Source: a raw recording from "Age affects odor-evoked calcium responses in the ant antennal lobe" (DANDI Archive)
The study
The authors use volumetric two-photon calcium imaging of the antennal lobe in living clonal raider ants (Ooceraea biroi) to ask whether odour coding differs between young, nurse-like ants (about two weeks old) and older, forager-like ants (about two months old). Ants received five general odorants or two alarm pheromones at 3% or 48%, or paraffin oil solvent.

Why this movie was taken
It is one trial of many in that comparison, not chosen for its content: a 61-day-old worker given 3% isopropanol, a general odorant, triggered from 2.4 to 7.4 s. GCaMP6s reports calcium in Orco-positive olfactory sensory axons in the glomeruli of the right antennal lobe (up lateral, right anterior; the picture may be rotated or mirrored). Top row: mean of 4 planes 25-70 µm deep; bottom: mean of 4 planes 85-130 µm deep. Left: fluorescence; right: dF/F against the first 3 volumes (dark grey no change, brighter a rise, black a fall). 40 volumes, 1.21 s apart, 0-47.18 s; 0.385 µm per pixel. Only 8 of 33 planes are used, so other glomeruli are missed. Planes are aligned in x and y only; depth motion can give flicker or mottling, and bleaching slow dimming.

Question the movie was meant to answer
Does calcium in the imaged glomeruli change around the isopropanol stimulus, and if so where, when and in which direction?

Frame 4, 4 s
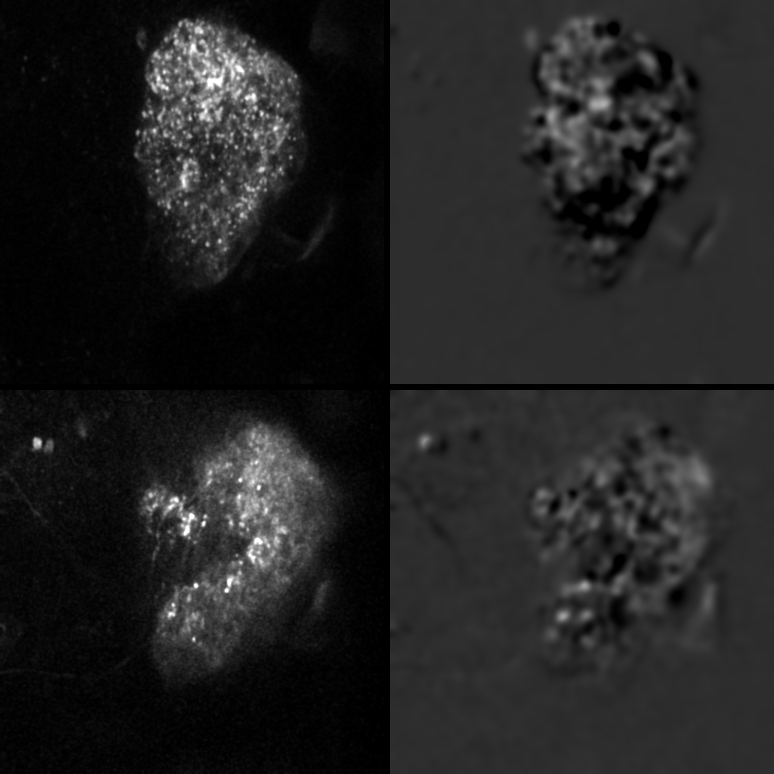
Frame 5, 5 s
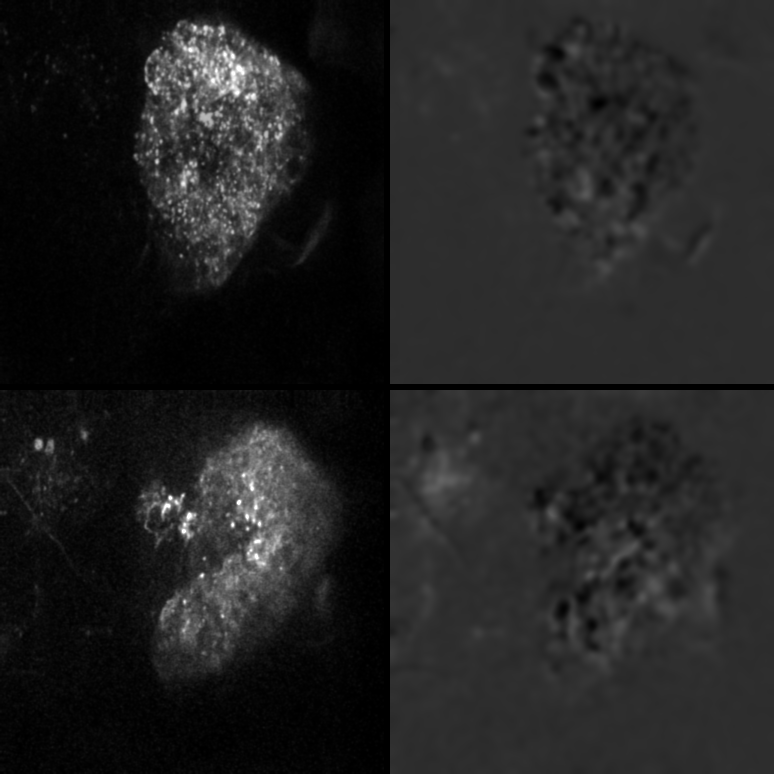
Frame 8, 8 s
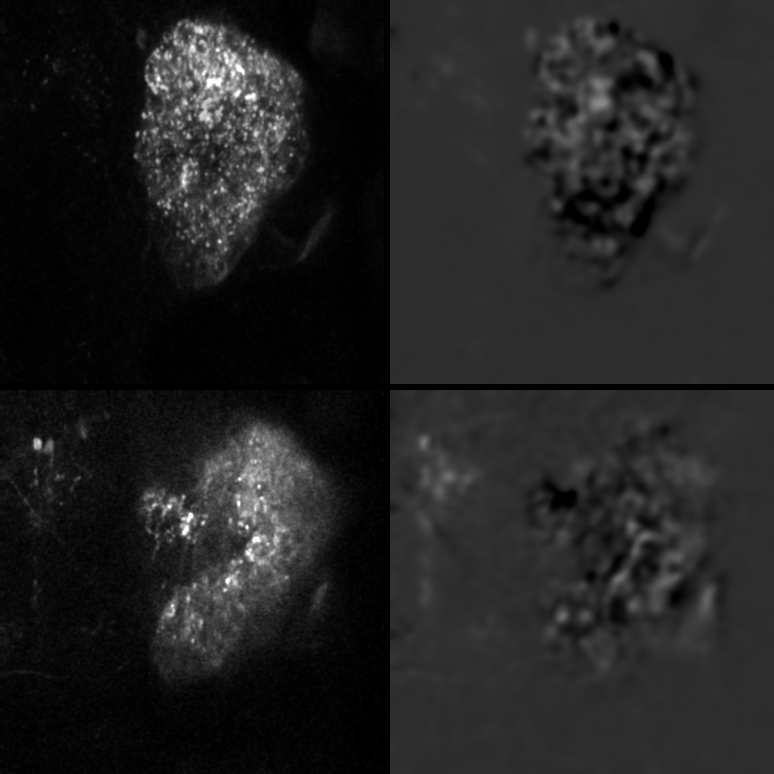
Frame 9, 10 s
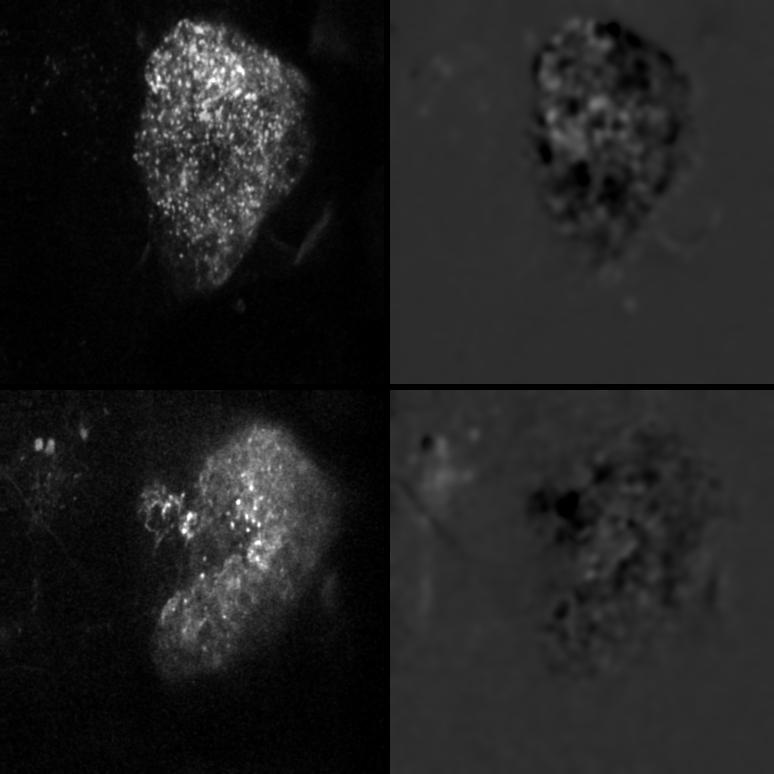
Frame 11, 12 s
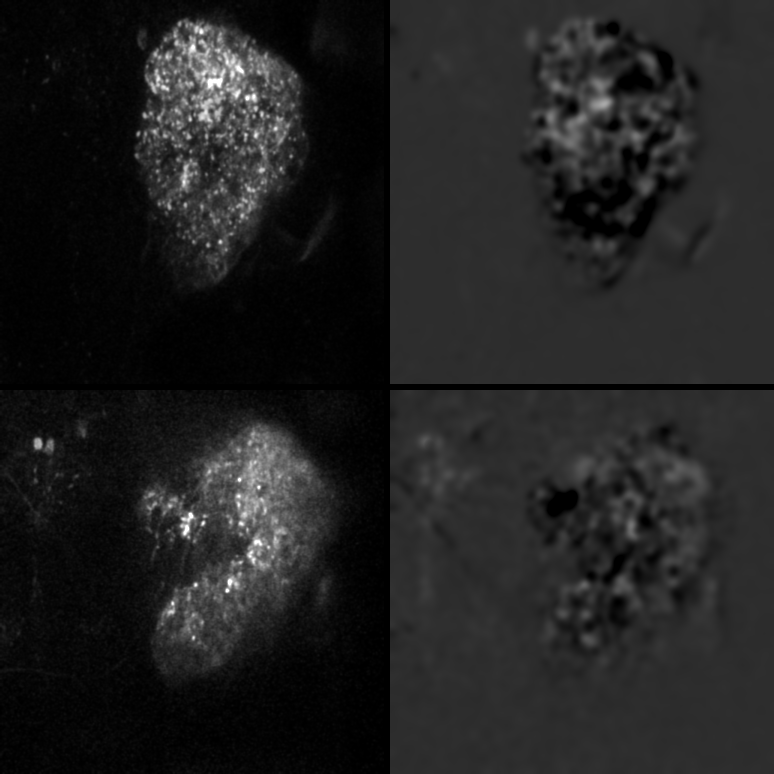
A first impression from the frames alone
Fibres outside the lobe give the only clear stimulus-timed calcium rise while the imaged glomeruli stay quiet. Seen: a diffuse patch of beaded fibres brightens within one volume at 5 s, keeps its pattern through 8 s although the lobe moves, then fades after odour offset and is near baseline by about 15 s. It does not return in the held displacements at 22-25 s or 31-47 s. Established: gradual decay after offset fits GCaMP6s, whereas displacement gives abrupt, reversible changes. Inference: a real, odour- or airflow-timed signal in neurites outside the glomeruli the study measured. They may be non-sensory cells carrying the indicator, or sensory axons that run elsewhere. My summary notes similar rises in other trials, but those are not visible here. The carrier neurons and the driving stimulus are unidentified.

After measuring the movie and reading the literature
Threads beside the smell centre light up
In one older ant, fine beaded fibres beside the brain's smell centre brightened about two to three seconds after the odour trigger in both isopropanol trials, and more weakly in one ethylpyrazine trial, but three other ants did not clearly repeat it and what the fibres are or respond to is untested.

First, what is missing: no solvent-only, air-only or no-puff trial was available, and the trigger time never varied, so the cause cannot be tested. The one test of generality came out against it: 0 of 3 other ants clearly repeat the response.

What is seen is solid for one ant. Beside its antennal lobe, fine beaded fibres almost invisible at rest light up at 4.8 s. The deep patch goes from 43 to 83 in one volume, peaks at 6 s and decays over about 4 s. Strings of beads appear in the raw fluorescence and vanish again; the deep count of bright puncta roughly doubles. The shallow planes show it as strongly.

Brain movement does not explain it. The brain jumps at 3.6 s, but when it returns to its starting posture later the beads are absent. With posture and slow trend regressed out and blank tissue subtracted, the rise stands 8-19 SD above prediction against a largest stray residual of 2.7. Averaging four planes can dilute or swap beads but is unlikely to create this at two levels.

The same ant repeats it in 2 of 2 further trials. A second isopropanol trial is strong at both levels. Ethylpyrazine is weaker, clear only in the deep planes (4-7 SD) and partly rising before the step. The largest deep step is at frame 5 in 3 of 3, and maps agree. Among other ants, one shows nothing, one a smaller rise from 7 s, and the young ant one that begins before the trigger. A late event I first took as spontaneous proved partly a global light change.

The claim of quiet glomeruli needs narrowing: a medial cluster falls by about 40% and recovers, in this trial only, and many planes are missing.

What the fibres are is inference. The nearest paper, on larvae of the Orco-GCaMP6s line, reports a few leaky Orco-negative neurons and mouthpart axons passing through the subesophageal ganglion; either might supply them. What drives them is equally open. Stimulus air is rerouted through a vial, and airflow alone evokes similar-length signals in flies. The weaker ethylpyrazine response speaks somewhat against a pure valve effect, but three trials cannot settle odour, airflow or arousal.

The parts of the source paper I read measure only the lobe, with time windows that would largely miss this signal. I found no report of stimulus-timed activity in these fibres. The remaining novelty is therefore small but real: an unmeasured, repeatable response outside the lobe in one ant. This region's traces in all trials, including paraffin oil, would decide its worth.

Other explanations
1. Depth motion bringing fibres into focus: about 4%. For: the brain jumps at frame 4, one volume earlier; motion was corrected in x and y only. Against: posture-regressed excess 8-19 SD, same posture later lacks the beads, smooth decay at two levels.
2. Airflow or valve transient sensed mechanically: about 28%. For: stimulus air is rerouted; two odours give similar maps; airflow alone gives fly mushroom-body calcium decaying with tau 3-4 s. Against: ethylpyrazine gave a weaker, slower response than isopropanol, which a pure valve effect does not predict; no air-only trial.
3. Arousal, movement or neuromodulation following the stimulus: about 24%. For: brain jump at frame 4; a pre-trigger rise and a second rise after 30 s in the young ant. Against: later brain jumps in this ant give no rise; behaviour was not recorded.
4. Response locked to scan start: about 8%. For: trigger time never varies; signal decays from frame 1. Against: abrupt step near 5 s in two trials.
5. Scattered light from a lobe response: about 1%. Against: lobe mean stays about flat (0.96-1.00 of baseline in the stimulus period) and the beads are sharp. The shallow blank rise leaves room for a small diffuse part.
6. Odour-evoked signal, in mouthpart Orco axons or off-target central neurons: about 35%. For: weaker for one odour than another. Against: only 3 trials; no dose or solvent comparison.

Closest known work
Nearest: PMC13692247 (opened in part). It examines the Orco-promoter GCaMP6s line in O. biroi larvae and reports a few GCaMP-positive, Orco-negative neurons (off-target or leaky) and mouthpart axons running through the subesophageal ganglion to the deutocerebrum. It is anatomy in larvae; what is left as new is stimulus-timed activity in fibres outside the lobe of an adult, seen in one ant.
PMC11265976 (opened in part): same data, glomeruli only.
PMC5063964 (opened in part): mosquito Orco axons from the labella reach the suboesophageal zone; no such recording in an ant.
PMC2603598 (opened in part): airflow alone drives fly mushroom-body calcium with tau 3-4 s; other cells and species.
PMC8691435 (opened in part): clean air activates honey bee glomeruli; inside the lobe.
PMC3496687 (opened in part): BmNPV ie1 expression was not evident in the nervous system of its lines (apart from some peripheral nerves in flies), so gives no support for marker-promoter leak.
PMC13733831 (abstract only): spontaneous sensory neuron activity in pupae.
The adult description of the line (the paper's reference 18) could not be opened.

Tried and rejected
- Projection or averaging: each panel is a mean of 4 planes 15 um apart from 8 of 33 planes, and dF/F is smoothed with dim pixels damped. Averaging could hide or dilute fibres, and depth shifts swap which beads are seen (pattern correlation falls to 0.13). It is unlikely to have created the rise, which is in the fluorescence panels, at two levels, and survives posture regression. Fixed contrast per movie rules out rescaling between frames; excerpting is not an issue, as all 40 volumes are included.
- Medial lobe fall: not clearly present in the ant's other two trials, so not claimed as a response.
- Lobe rises: none of comparable size found here after removing motion components; the same measure does find a deep spot rising by +0.59 in the young ant and the medial fall. Strong motion and missing planes mean silence is not shown.
- Late event near 37 s in rec_16047760: after blank subtraction it is no longer the largest step, so it is partly a global light change; I no longer count it as clear evidence of spontaneous activity. A delayed rise from frame 7 (4-5 SD deep, about 3 SD shallow) remains.
- Other ants: regions matched by rough position only; the same fibres may not be in view.

